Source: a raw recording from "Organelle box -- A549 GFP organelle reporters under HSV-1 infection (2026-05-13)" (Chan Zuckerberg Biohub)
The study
The archive films live A549 human lung adenocarcinoma cells, each well carrying one GFP-tagged organelle marker, either uninfected or given mCherry-tagged herpes simplex virus 1 (HSV-1) at MOI 3, on a spinning-disk confocal.

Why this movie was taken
It is one of 15 infected fields (well B5) with GFP-tagged RPL36, a marker for ribosomes; 8 uninfected fields (well A5) are the control. Fields of one well may overlap and are not independent replicates. It was not chosen for what it shows and may be uneventful. Top left: GFP-RPL36, the archive's maximum projection, which may not span the cells' whole depth. Top right: label-free phase, reconstructed from brightfield. Bottom left: the virus's mCherry, which fills infected cells. Bottom right: Hoechst (DNA). The last three are single planes. There are 8 frames, at 0, 3, 6, 9, 12, 15, 18 and 21 h after virus was added; cells can move, divide or detach unseen between them. Scale 0.352 µm per pixel. Fluorescence is shown at fixed contrast with gamma 0.7; the brightest parts can saturate. No correction for bleaching, drift or focus was added.

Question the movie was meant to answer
What, if anything, changes in the ribosome marker, the viral signal, the DNA stain and the cells' appearance over 21 h after virus is added?

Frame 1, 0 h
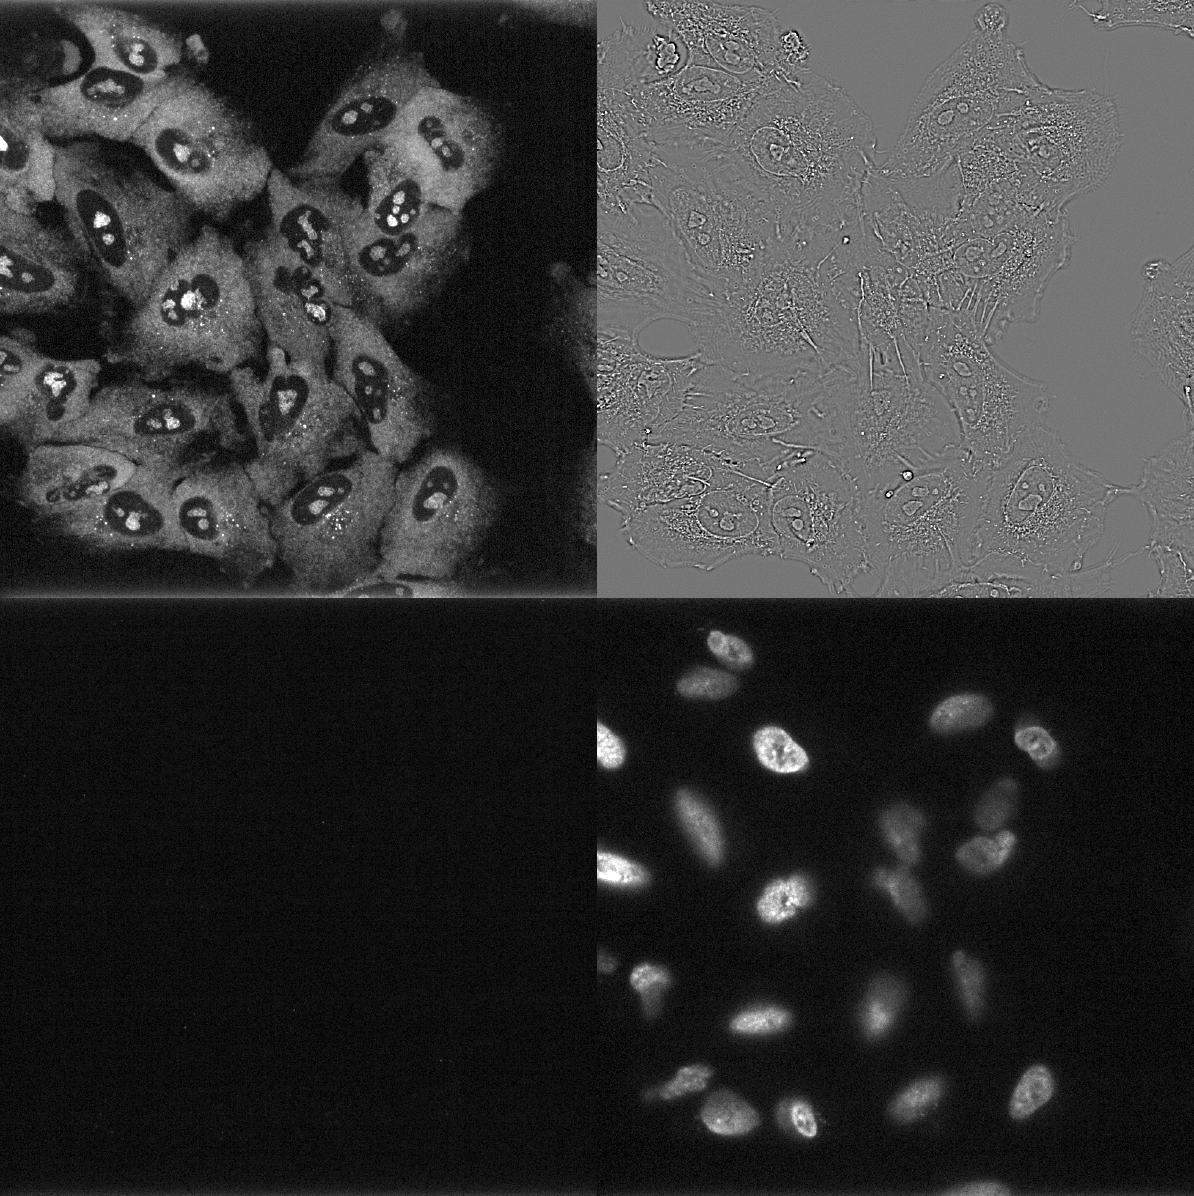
These A549 lung cells are in a working, ribosome-producing state, with no sign yet of infection. RPL36 is a protein of the large ribosomal subunit. It is made in the cytoplasm, imported into the nucleus and built into pre-60S particles in the nucleolus, which are then exported to join the translating pool. GFP-RPL36 shows both ends of that route: compact, bright nucleoli, often several per nucleus, and a cytoplasm filled with signal, separated by a dark nucleoplasm where subunits in transit are presumably too sparse to stand out. The small bright cytoplasmic specks are of unknown identity.

The cells lie flat and spread in a patchy sheet with open edges, and their nucleoli are also distinct in phase. Hoechst marks mostly oval interphase nuclei, some lobed or indented; their uneven brightness partly reflects focus in a single plane.

HSV-1 is known to deliver its DNA through nuclear pores, then transcribe and replicate it in the nucleus while relying on host ribosomes for every viral protein. The experiment asks whether that takeover alters the nucleoli, the ribosome pool and the chromatin. No cell shows mCherry above background, as expected before viral gene expression; this cannot tell us whether particles have already bound or entered.

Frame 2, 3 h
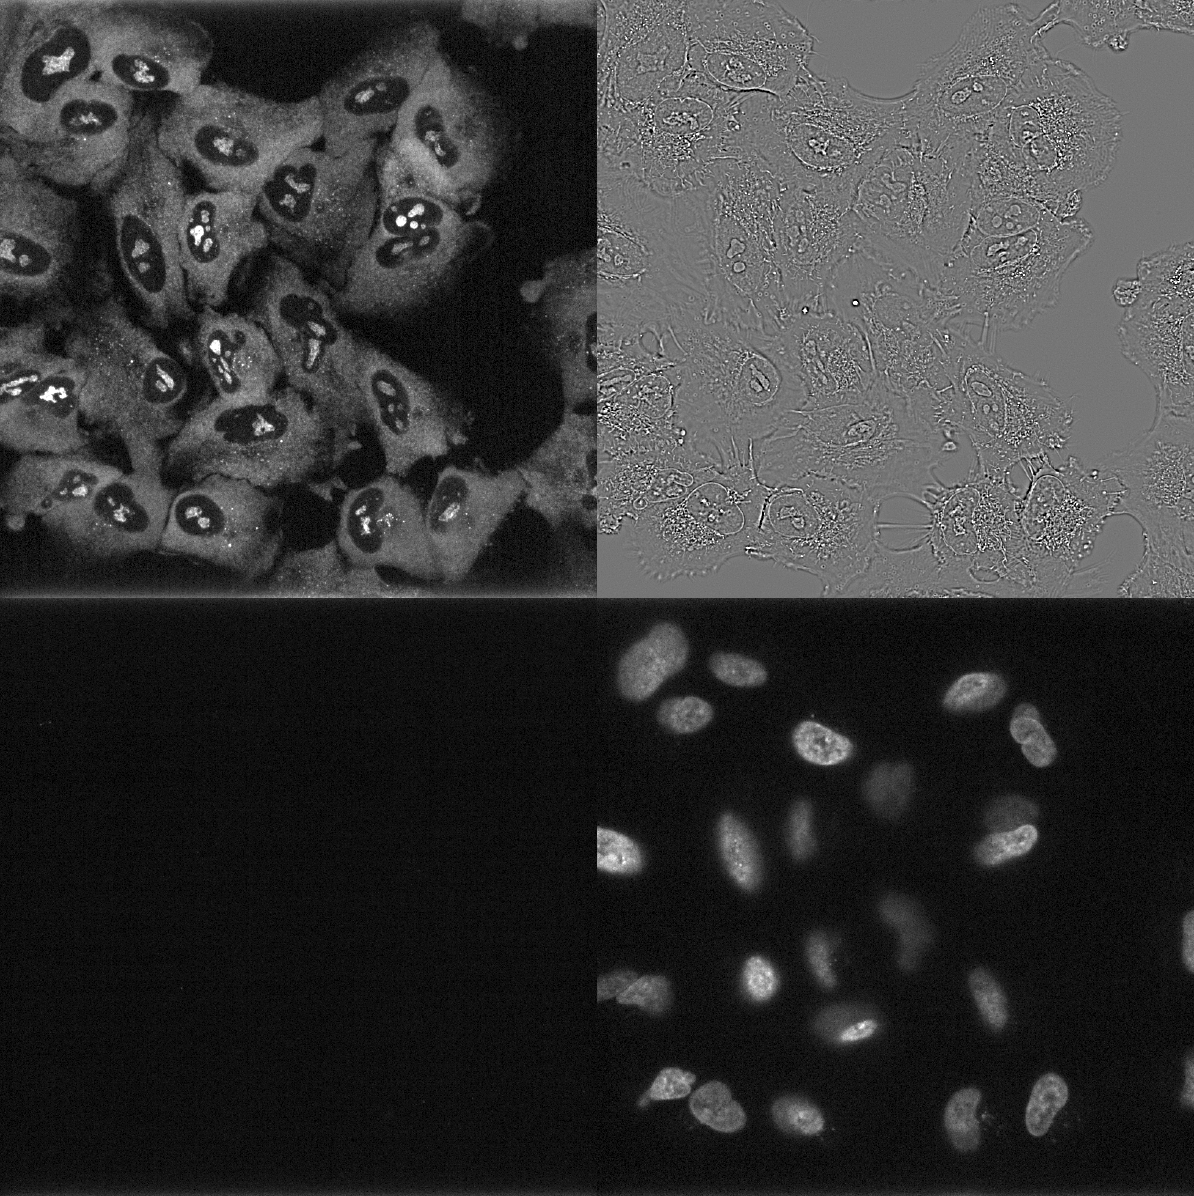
Three hours in, the cells still behave like healthy, ribosome-making epithelium. They crawl and rearrange, spreading flat with broad edges, and none shows mCherry above background. RPL36 still fills compact or elongated bright nucleoli and the cytoplasm, with dark nucleoplasm between, so neither end of the ribosome route is visibly disrupted. In other cells, HSV-1 immediate-early genes are often active by now, but fluorescent virus protein must also accumulate and mature; infection could therefore be under way unseen.

Near the sheet's middle, two small, bright-nucleolus cells occupy a region that held fewer cells before. They could be daughters of an unseen division, or migrants. A large-nucleus cell at the upper edge probably crawled in.

Chromatin remains spread through the nuclei, with no consistent clearing or margination. One nucleus has an intense Hoechst patch, but nuclei cut at their edge by a single focal plane can look like this, as one did at 0 h, so it is not evidence of viral remodelling.

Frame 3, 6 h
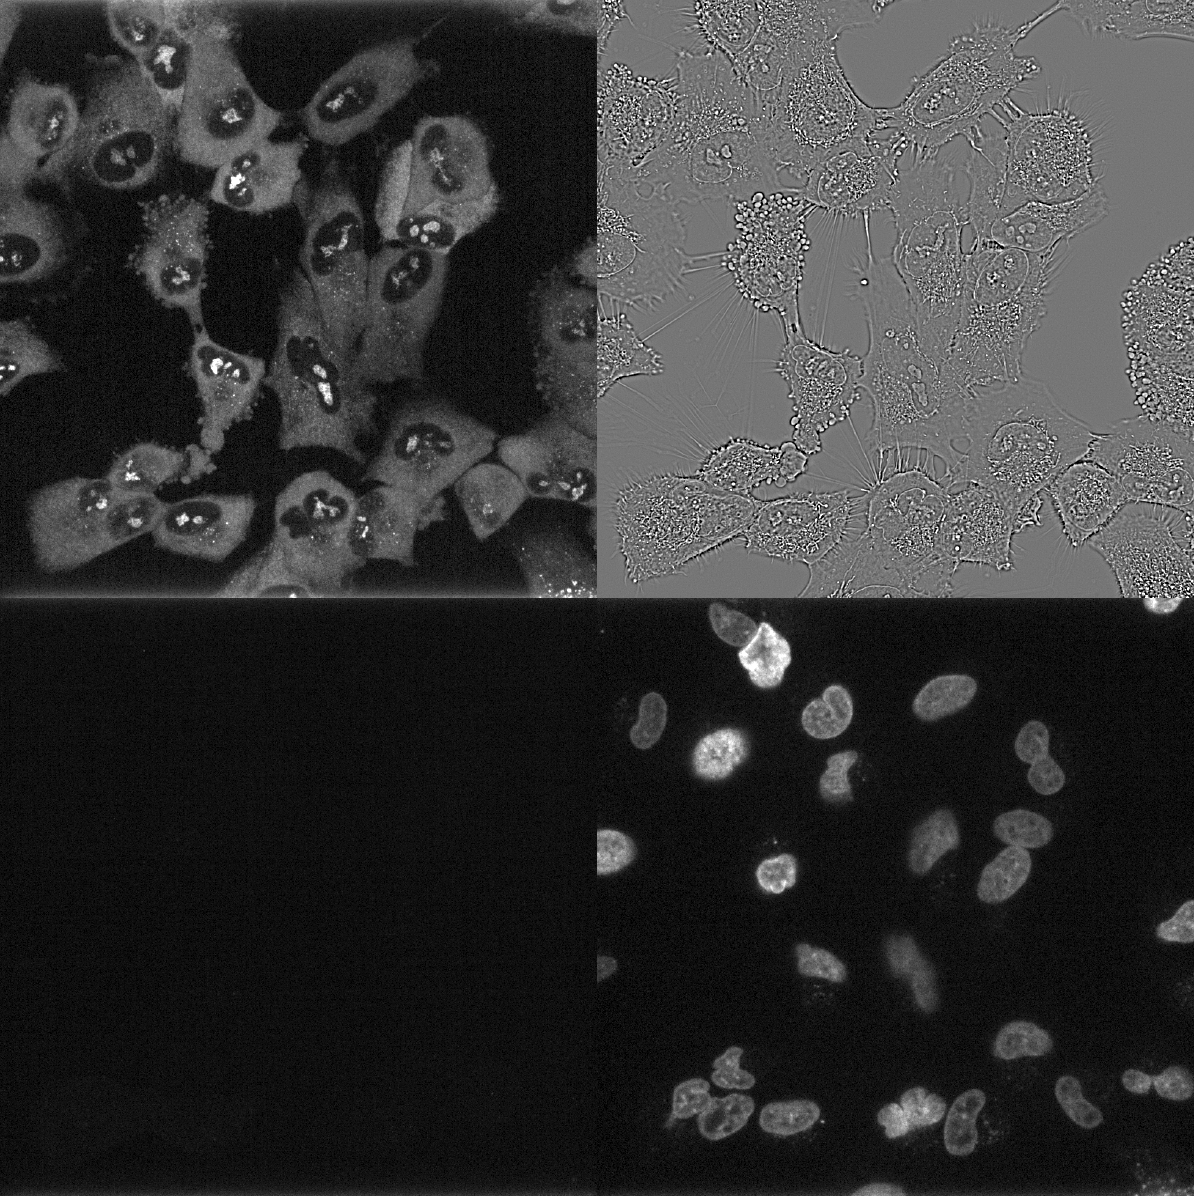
The cells are pulling in and losing their spread, joined shape, the first large change in this field: cell cover falls from about 60% to 49%. Bare gaps open through the sheet, and phase shows straight, thin retraction fibres spanning them, probably membrane still tied to old adhesion sites as cell bodies withdraw. Several cells are covered in rounded blebs. RPL36 signal fills many of these, so they contain cytoplasm; blebs usually form where actomyosin pressure lifts membrane off its cortex.

Viral expression is only just detectable. The lower-left cells carry a mCherry trace slightly above background, and a lower-right cell probably does too, while the blebbing cells are dark. Retraction therefore runs ahead of the reporter. Three uninfected fields were still spreading at this age, whereas two other infected fields retracted, so infection or the inoculum is a likelier cause than imaging stress alone. In HeLa cells, HSV-1 cytopathic effect was reported from 8–10 h (PMC6249643).

Ribosome production is not visibly dismantled: nucleoli stay bright against dark nucleoplasm, though some look thinner or more broken up, within a range already seen. The faintly positive lower-left nuclei have uneven Hoechst with slightly stronger rims, possibly early remodelling. A few other nuclei are brighter and wrinkled or lobed, perhaps because retracting cells flatten them less, though focus contributes.

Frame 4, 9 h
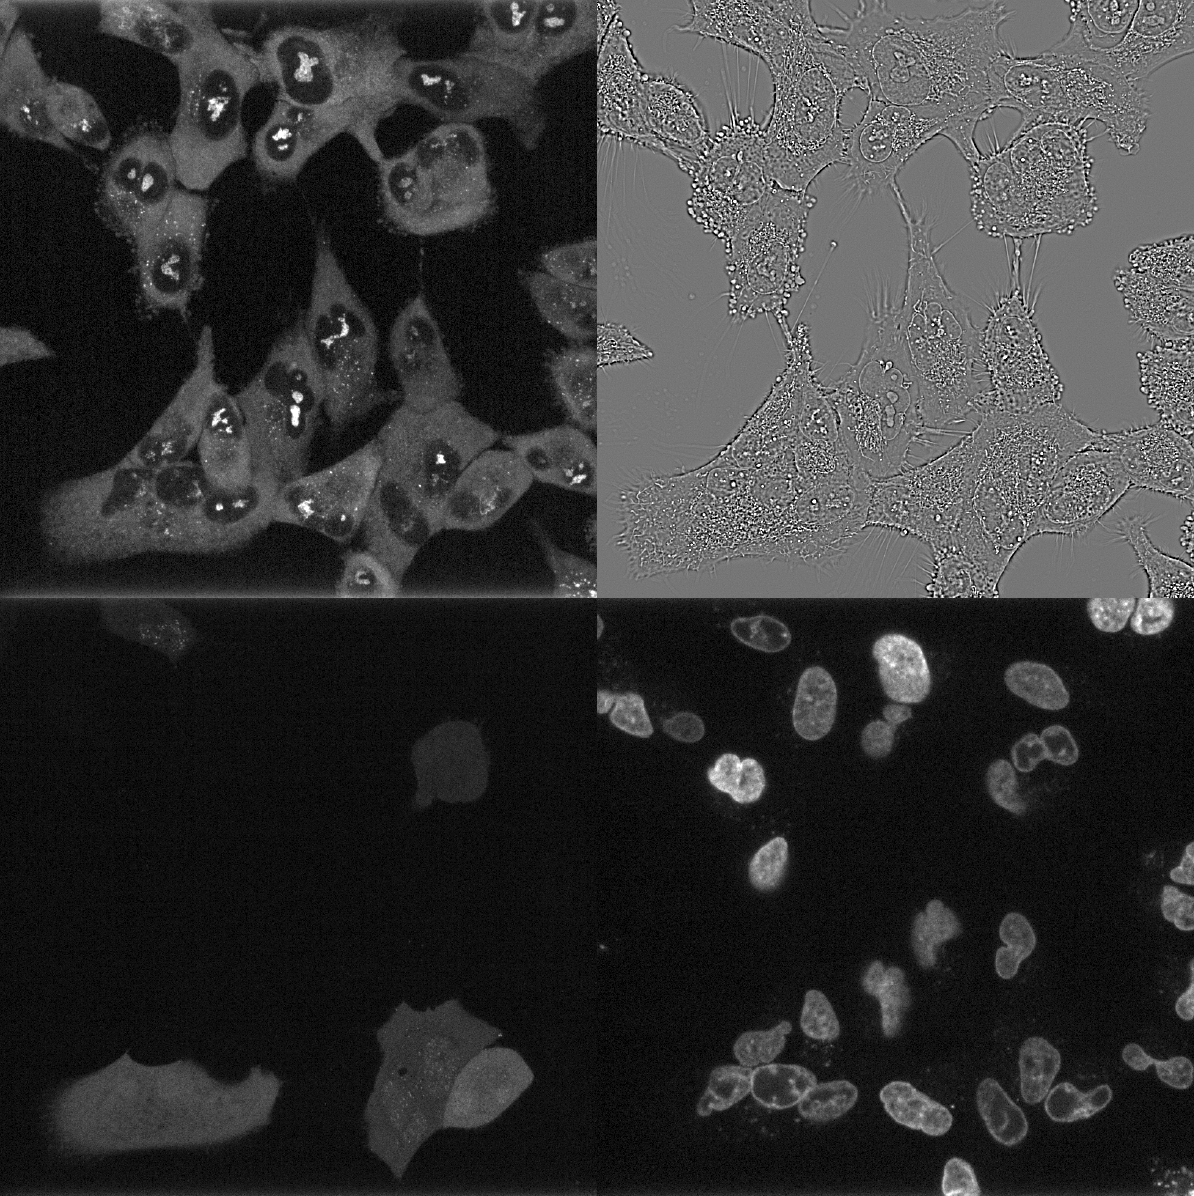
Infection is now plain: several cells have accumulated viral mCherry at different levels, while neighbours remain dark. At MOI 3 this staggering probably reflects unequal virus entry and viral gene-expression timing.

Many of the mCherry-positive cells' nuclei have also been remodelled. Hoechst forms a thin rim with a few strands around a cleared interior, as expected when HSV-1 replication compartments expand and push host chromatin outward (PMC6832731), although this movie does not label those compartments. In several of these nuclei, RPL36-marked nucleoli are dimmer or more broken up than the compact, bright nucleoli of most mCherry-negative cells, suggesting disturbed large-subunit assembly. A nucleus in each of the two lower positive domains still has bright nucleoli, so the change is uneven; cytoplasmic RPL36 persists.

The lower-left mCherry domain holds three nuclei where a two-nucleus cell and a separate neighbour lay at 6 h, and the lower-middle domain holds two nuclei that a cell border then divided. Each now has a nearly shared mCherry level without a visible border, which favours viral glycoprotein-driven fusion, though the merging was not filmed and overlap is not fully excluded.

Heavy blebbing is mostly on cells that still lack mCherry, while the brightest positive cells stay spread. One blebbed, mCherry-dark cell above the lower-middle group has already lost its bright nucleoli, so blebbing may mark infection before the reporter rather than an unrelated stress.

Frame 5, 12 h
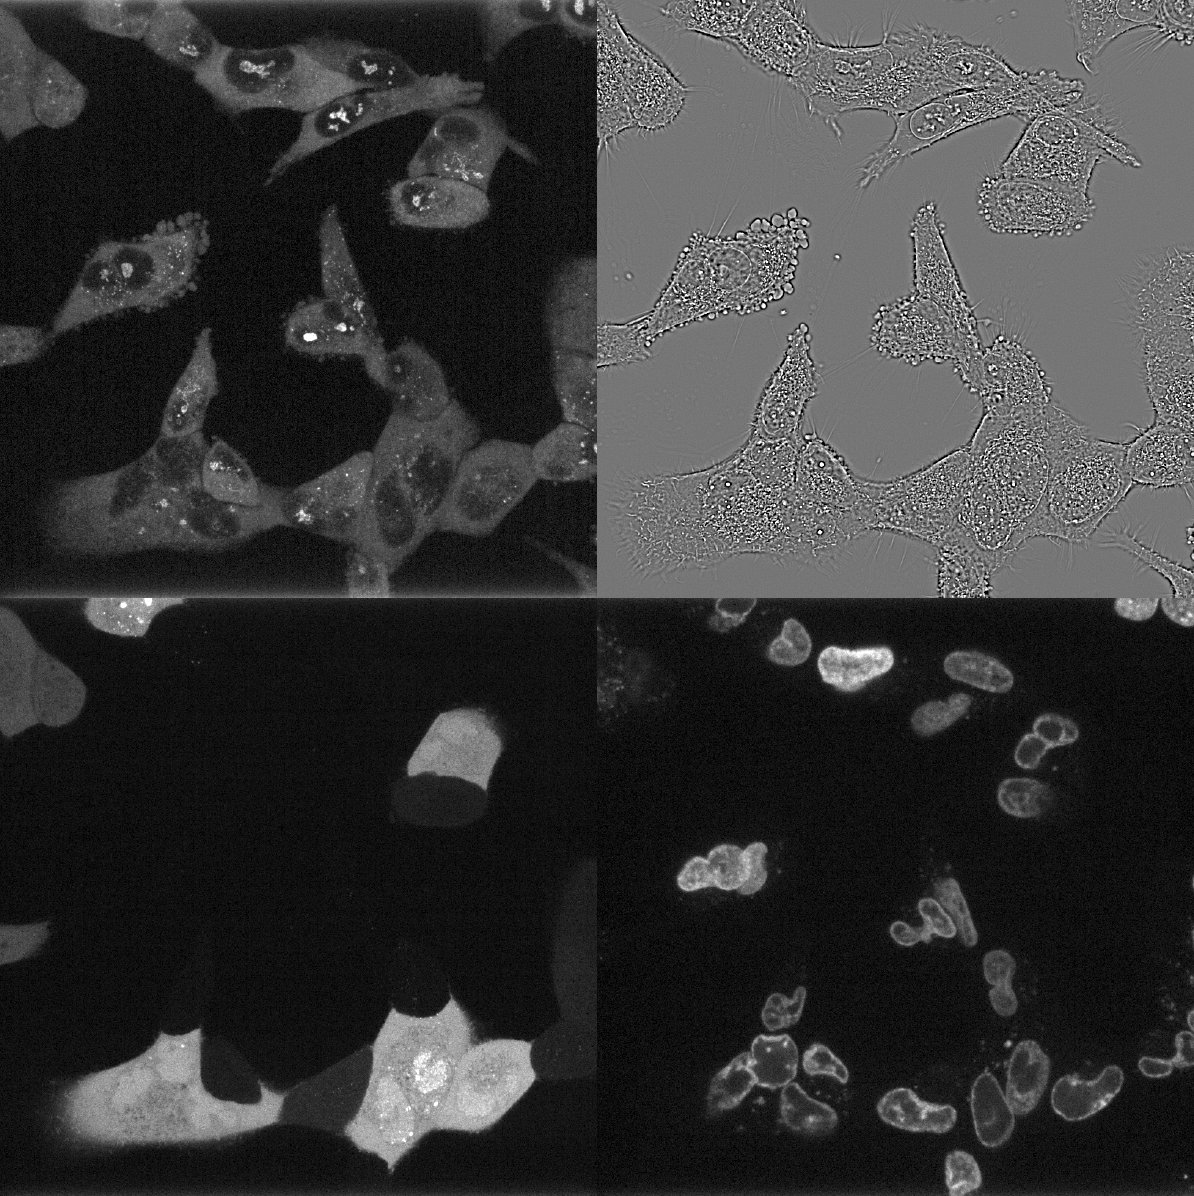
Infected cells have moved into high viral expression. The cells that were mCherry-positive at 9 h are now much brighter, and others, including cells at the top and left edges, are clearly positive. A later-starting group glows faintly: the lower cell of the upper-right pair, cells at the right edge, and most neighbours of the bright lower domains.

Nucleolar loss is now clearer: the strongest expressers have mostly dark nuclei with only weak or scattered RPL36, including the lower-middle nucleus that still had a bright nucleolus at 9 h. Several mCherry-dark cells near the top keep bright nucleoli. Cytoplasmic RPL36 persists, so large-subunit assembly is probably failing while existing ribosomes remain available for viral translation. In that lower-middle nucleus, granular mCherry gathers where Hoechst is thin, perhaps a viral compartment.

Thin Hoechst rims also appear in faintly positive cells and in the lobed nucleus of one blebbing, mCherry-dark central cell, which still has bright nucleoli. Chromatin may be moving outward there before detectable reporter, but some lobed nuclei in uninfected cells show similar outlines.

The lower-left domain still encloses three nuclei at a shared mCherry level, bordering much dimmer neighbours sharply. This favours one multinucleate cytoplasm over overlap, probably formed by fusion since 6 h.

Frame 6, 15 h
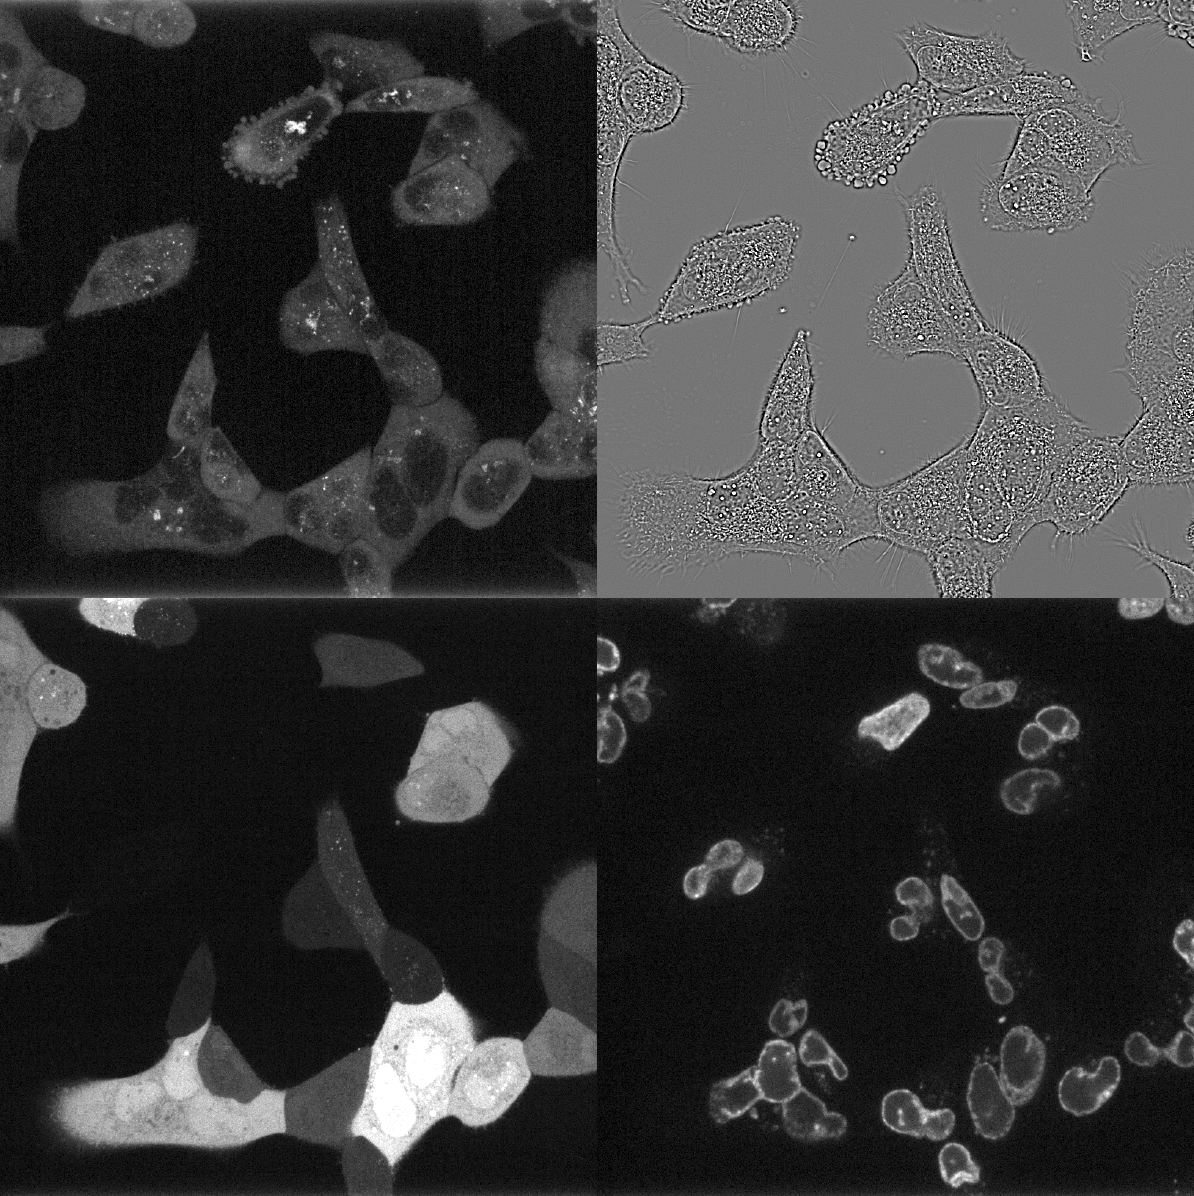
Visible infection now extends from the early expressers to most of the field. The lower cell of the upper-right pair went from faintly to strongly positive, two central cells went from dark to faint or moderate, and the faint cells at the right edge and between the two bright lower groups have brightened. The bright nucleoli in that pair cell and the lobed central cell have faded to small specks, linking failing large-subunit assembly more closely to infection.

The lobed central cell had a Hoechst rim while mCherry-dark at 12 h, which may mean chromatin remodelling before detectable reporter; its elongated neighbour was still filled then and has gained its rim along with mCherry. The isolated left cell has lost its bright nucleoli with only a trace of mCherry just above background. Delayed expression from the original inoculum may therefore explain some latecomers, although secondary spread remains possible.

The oldest lower-middle infection now concentrates mCherry strongly in two nuclei, suggesting viral product building up there. Blebs have receded on the pair cell, the central cells and much of the isolated left cell as mCherry appeared or rose, while the heavily blebbing top cell remains mCherry-dark with a bright nucleolus. Blebbing thus looks like a passing phase that comes before strong viral expression, though it does not show what drives it.

